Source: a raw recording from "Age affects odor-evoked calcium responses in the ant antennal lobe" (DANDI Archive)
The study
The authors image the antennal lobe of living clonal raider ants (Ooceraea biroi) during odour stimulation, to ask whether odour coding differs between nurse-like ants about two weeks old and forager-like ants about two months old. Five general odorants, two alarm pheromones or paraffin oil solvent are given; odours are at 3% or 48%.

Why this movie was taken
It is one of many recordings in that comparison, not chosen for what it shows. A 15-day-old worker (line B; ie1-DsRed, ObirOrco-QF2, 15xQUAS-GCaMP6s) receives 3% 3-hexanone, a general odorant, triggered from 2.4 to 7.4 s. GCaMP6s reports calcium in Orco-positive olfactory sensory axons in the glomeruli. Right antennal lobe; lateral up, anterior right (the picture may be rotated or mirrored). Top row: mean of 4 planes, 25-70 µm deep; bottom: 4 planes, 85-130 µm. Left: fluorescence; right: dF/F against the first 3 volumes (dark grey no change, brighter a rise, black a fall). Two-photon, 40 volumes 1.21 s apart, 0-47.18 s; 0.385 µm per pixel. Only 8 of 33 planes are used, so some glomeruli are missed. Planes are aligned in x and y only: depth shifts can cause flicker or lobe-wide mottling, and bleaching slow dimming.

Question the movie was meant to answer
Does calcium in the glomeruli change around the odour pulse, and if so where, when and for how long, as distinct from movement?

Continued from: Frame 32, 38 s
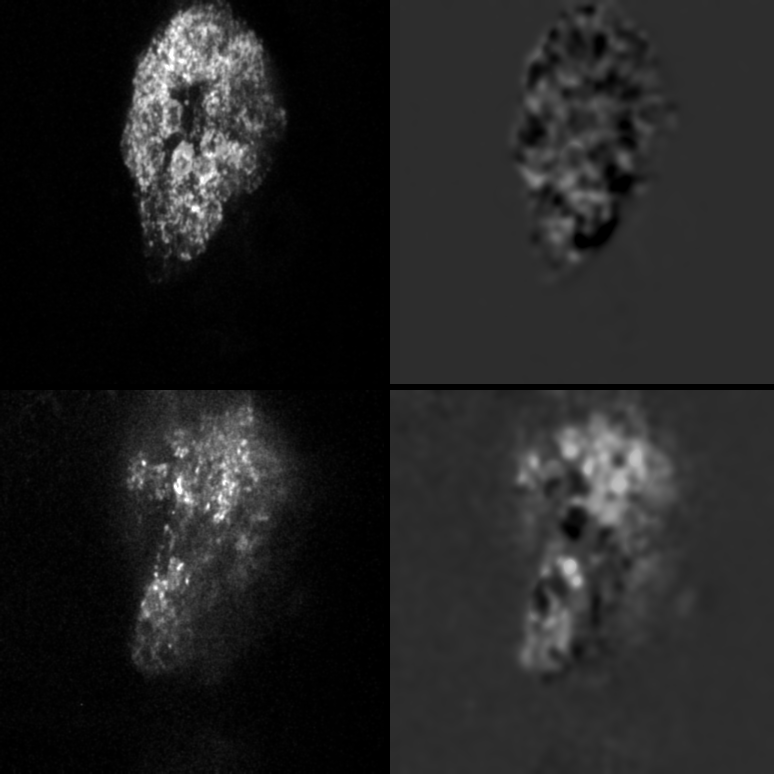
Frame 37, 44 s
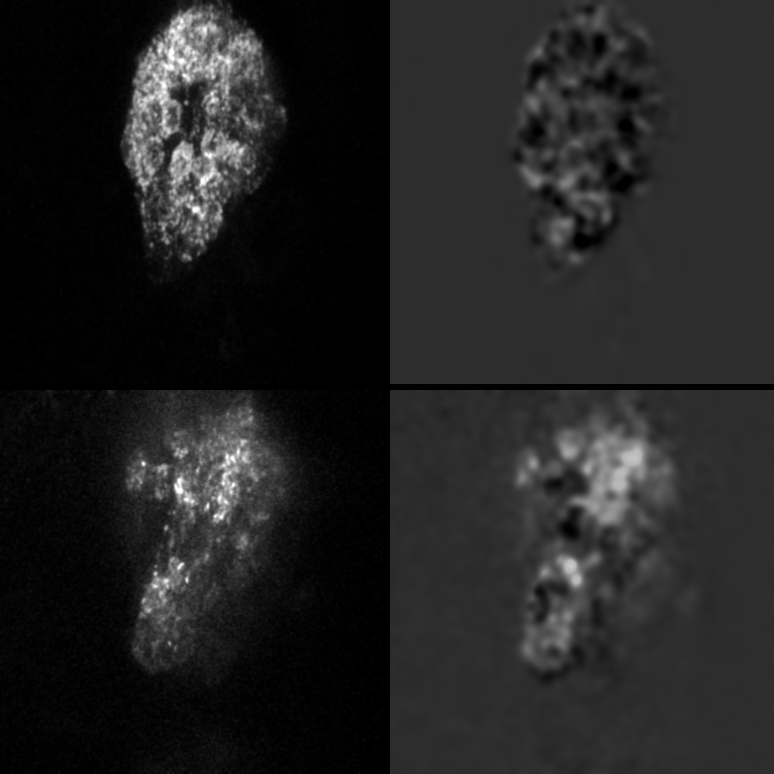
The deep lateral terminals still hold raised GCaMP6s signal about 36 s after the valve closed, and the tissue shows only slow, small rearrangement. The strong low along the shallow medial edge shrinks by 39 s, while shallow mottling persists with little change. The lobe has thus stayed displaced rather than returned to rest, close to where it was at 2-4 s.

The two central spots left at 38 s persist almost unchanged to 42 s and soften only slightly by 44 s, their area holding near 55%. A drop followed by a plateau leaves open how much of the earlier loss was calcium and how much a deep shift. The deep medial area gains a rim around a growing hollow at 44 s, resembling its earlier displaced states, so it says little about firing.

The lateral core tightens as its dark spot fills and the small posterior patches dim slightly. At about 44% it has lost nearly half of the 80% it reached at 13 s, so its calcium is probably declining, but slowly. With the shallow anatomy matching 2-4 s, when this core read 10-13%, a fixed depth offset would leave roughly 30% unexplained. Prolonged firing or lingering 3-hexanone suits that remainder.

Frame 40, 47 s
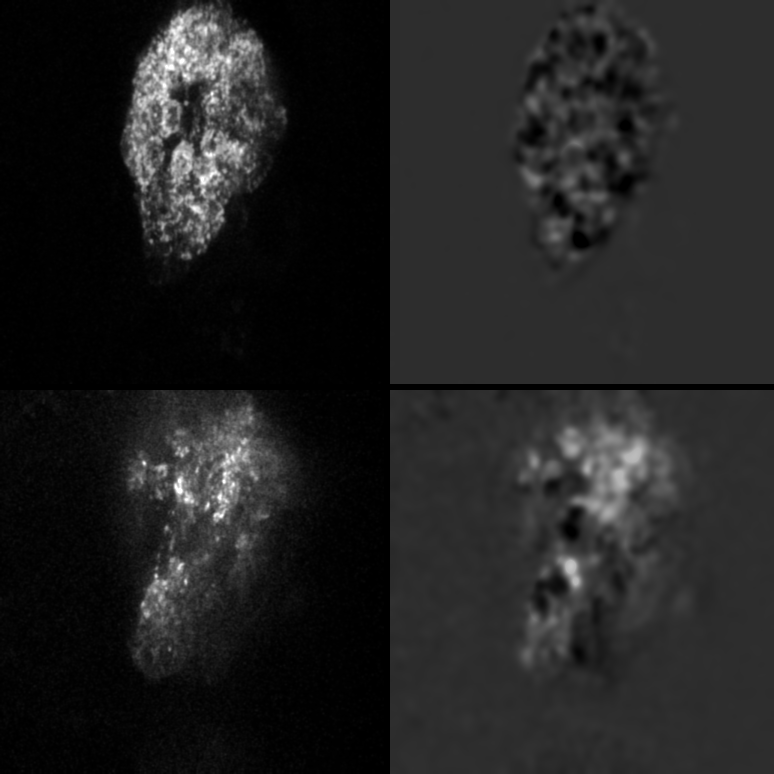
The deep lateral terminals still hold raised GCaMP6s signal about 40 s after the valve closed, at about 39%, roughly half their peak, while small changes continue in the medial lobe. The medial area loses brightness over 45-47 s: its rim breaks open, the low at its tip fades, and a new low grows along its anterior edge. Opposite changes at its borders suggest some drift or tilt, although the cluster's mean has also fallen almost to baseline, so its calcium may have ended. The two central spots persist, slightly reduced, and shallow mottling continues.

The recording ends without a clear return to baseline. The best candidate response to 3-hexanone remains the deep lateral, central and medial rise that built between about 6 and 13 s, probably from several receptor classes, with a weaker rise along the shallow posterior-medial margin that is now about 5%. The shallow outlines still match 2-4 s, when the lateral terminals read only 10-13%, so most of the remaining lateral signal is probably lasting calcium, with a smaller share from depth offset. Prolonged firing or lingering odour could sustain it. A second 3-hexanone trial in this ant repeats the deep pattern more strongly, while an ethanol trial with jumps of its own does not; solvent trials would complete the test.

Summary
Olfactory sensory axons carry odour signals from the antenna into glomeruli. Odorant receptors with Orco open, the neurons fire, calcium enters the terminals and transmitter passes to unlabelled partners. GCaMP6s reports that calcium in the sensory axons only.

The lobe shifts one way at 2-4 s, around odour onset, and jumps the other way at 6 s, so early changes cannot be separated from displacement. From 6-7 s the deep terminals brighten, and by 13 s lateral, central and medial groups of glomeruli are raised by about 80-120%. Near 15 s the shallow anatomy again matches 0 s while the deep rise remains, so odour-driven calcium entry is its likeliest source. A weaker rise of 10-13% appears along the shallow posterior-medial margin.

From 18 s the lobe drifts back toward its 2-4 s position, goes beyond it at 33-34 s and settles near it from 35 s. The rise decays slowly and unevenly: at 47 s the medial cluster is almost at baseline, and the lateral and central groups are at roughly half their peak or less.

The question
Yes for where and when, partly for how long. Calcium most likely rises in several deep glomeruli, laterally, centrally and medially, and weakly in the shallow posterior-medial margin. It becomes visible at 6-7 s, while the valve is open, and builds to about 13 s. The best evidence is near 15 s, when shallow outlines match rest, deep terminals are bright, and a small rounded posterior glomerulus beside the lateral group stays unraised. Two other trials in this ant agree: a second 3-hexanone trial raises the same deep groups more strongly and spares the same posterior glomerulus, while ethanol, with jumps of its own, gives no such rise. After 35 s the position resembles 2-4 s, when the lateral terminals read only 10-13%, so their 39% at 47 s is mostly lasting signal and only partly depth offset. A weak response before 6 s could be hidden.

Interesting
1. The response is mainly deep and spans several glomeruli while the posterior neighbour stays unraised, and this repeats in a second trial. Receptors sensitive to this ketone may project to particular territories. Fairly sure of the pattern, unsure of the receptors; other ketones, solvent trials and all 33 planes, matched to a glomerular map, would test it.

2. The response long outlasts the pulse. In fly sensory axons about a quarter of responses are prolonged, but in most glomeruli rises return to baseline within 20 s of odour offset (PMC5960692). In two other ants given the same pulse the deep rise is smaller and is nearly gone by about 12-20 s, so odour lingering in the delivery line alone is an unlikely cause; prolonged firing or odour held at this antenna is a guess. Antennal recordings with a photoionisation detector would separate these.

3. The lobe jumps between positions. A jump between 5 and 6 s occurs in both 3-hexanone trials of this ant, whereas in its ethanol trial the largest comes at about 12 s. Muscle contraction or haemolymph pumping could push the brain. The movement is certain, its cause a guess, and a link to odour only suggested by two trials; filming the antennae, mouthparts and abdomen during odour and solvent trials would test this.

